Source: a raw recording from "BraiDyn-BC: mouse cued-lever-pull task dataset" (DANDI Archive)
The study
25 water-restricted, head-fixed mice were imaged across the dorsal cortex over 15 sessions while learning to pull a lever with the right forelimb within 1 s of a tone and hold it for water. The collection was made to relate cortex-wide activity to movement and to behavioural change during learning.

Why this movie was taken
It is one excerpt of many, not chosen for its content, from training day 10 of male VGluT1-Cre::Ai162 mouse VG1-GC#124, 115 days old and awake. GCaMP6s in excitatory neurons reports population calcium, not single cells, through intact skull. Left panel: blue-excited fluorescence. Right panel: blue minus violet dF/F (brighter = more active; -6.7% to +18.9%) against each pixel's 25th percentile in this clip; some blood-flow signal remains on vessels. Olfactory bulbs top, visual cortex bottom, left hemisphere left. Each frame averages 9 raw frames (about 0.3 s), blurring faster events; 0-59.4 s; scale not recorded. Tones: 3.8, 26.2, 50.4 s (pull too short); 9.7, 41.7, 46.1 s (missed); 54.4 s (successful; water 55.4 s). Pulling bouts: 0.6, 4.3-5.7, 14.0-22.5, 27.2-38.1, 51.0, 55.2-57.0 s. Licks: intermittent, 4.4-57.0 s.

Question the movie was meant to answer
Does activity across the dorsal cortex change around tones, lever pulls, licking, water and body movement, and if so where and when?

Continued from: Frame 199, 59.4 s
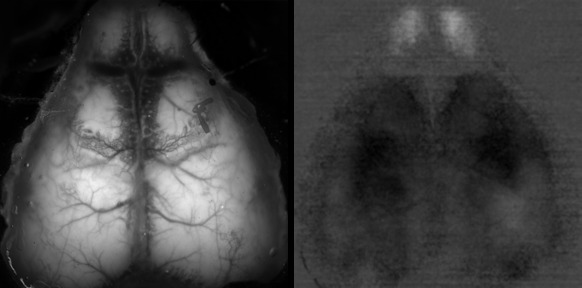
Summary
VGluT1-expressing neurons link sensation, action and internal state across the cortex, and GCaMP6s reports their summed calcium with a lag of up to about a second. Here excitatory activity moved through recurring, mostly bilateral patterns. Sensorimotor cortex began in a trough (0 s). Parietal patches rose around the first failed pull (4.5–6.6 s), persisted through much of the long bouts (16.5–21.9 and 28.2–38.1 s), when the load sensor showed two to four times average movement, and faded around release (23.1 s). They returned around the brief pull (51–53 s) and the successful one (55.8–57.0 s). Between pulls, frontal and probable barrel cortex dominated without licking at 9.3–9.6 and 25.5 s; a similar anterolateral band appeared amid licking at 42–45.6 s, while a broader lateral surge overlapped licks at 39.6 s. Visual cortex commonly outlasted parietal activity, and deep lateral troughs often followed (7.8, 11.7, 53.1, 59.4 s). The olfactory bulbs followed partly independent swings, probably related to sniffing. Veins changed separately, sometimes within one frame, so blood, pressure or brain movement also shaped the record.

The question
The movie answers this partly. Activity clearly changes around pulls and body movement: parietal cortex is active on both sides at 5.4, 21.9, 30.6 and 57.0 s, and its signal rises and falls with the load sensor over 2 s averages (r about 0.7), whereas frontal cortex does not (about 0.1). It also rose without a pull and with little load signal (10.2–10.5 s), so it is not pull-specific. No dominant left forelimb-motor focus appeared.

Tone responses are unclear. Venous steps at 4.2, 9.9, 26.4, 50.7 and 54.6 s coincide with the cortical gains, and frontal-barrel activity at 9.6 s and medial activity at 49.8–50.1 s preceded their tones. Licking without pulling (39.4–44.9 s) coincided with active frontal-lateral cortex, but the bands did not follow lick bouts closely. Activity before the successful pull preceded the water, pulling and licking overlapped it (55.8 s), and failed pulls showed similar sequences, so no reward effect can be isolated.

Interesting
1. Abrupt venous brightening followed six of seven tones, weakly at 41.7 s and not at 46.1 s, but also accompanied untoned pulling; across the clip it tracked body load (r about 0.8). The veins became less dark in the raw signal while the area outside the brain barely changed, which argues against cue light. In another session of this mouse, several missed tones brought no step. Movement-linked pressure that empties the veins is likeliest, as draining veins lose blood at locomotion onset (PMC11931294); I am fairly confident it is not neural. Measure vein diameter and intracranial pressure with body video.

2. Paramedian frontal activity coincided with depressed bulbs at 9.3–9.6, 12.6–13.2 and 25.5 s, without recorded licks. Whisking and breathing may switch together. The bulbs were also low at 53.1–54.3 s with frontal cortex quiet, so the link is not fixed and the cause is a low-confidence guess. The left-bulb collapse at 39.0–39.6 s may need unequal nostril airflow. Record whiskers and airflow in each nostril, then block one nostril.

3. Right-weighted lateral troughs followed broad activation by about two seconds (7.8, 11.7, 53.1 s), the last while the mouse was nearly still. Delayed blood inflow, reduced firing or both could explain them; I am moderately confident the lag recurs. Test with electrode recordings and multiwavelength haemoglobin imaging across many sessions.

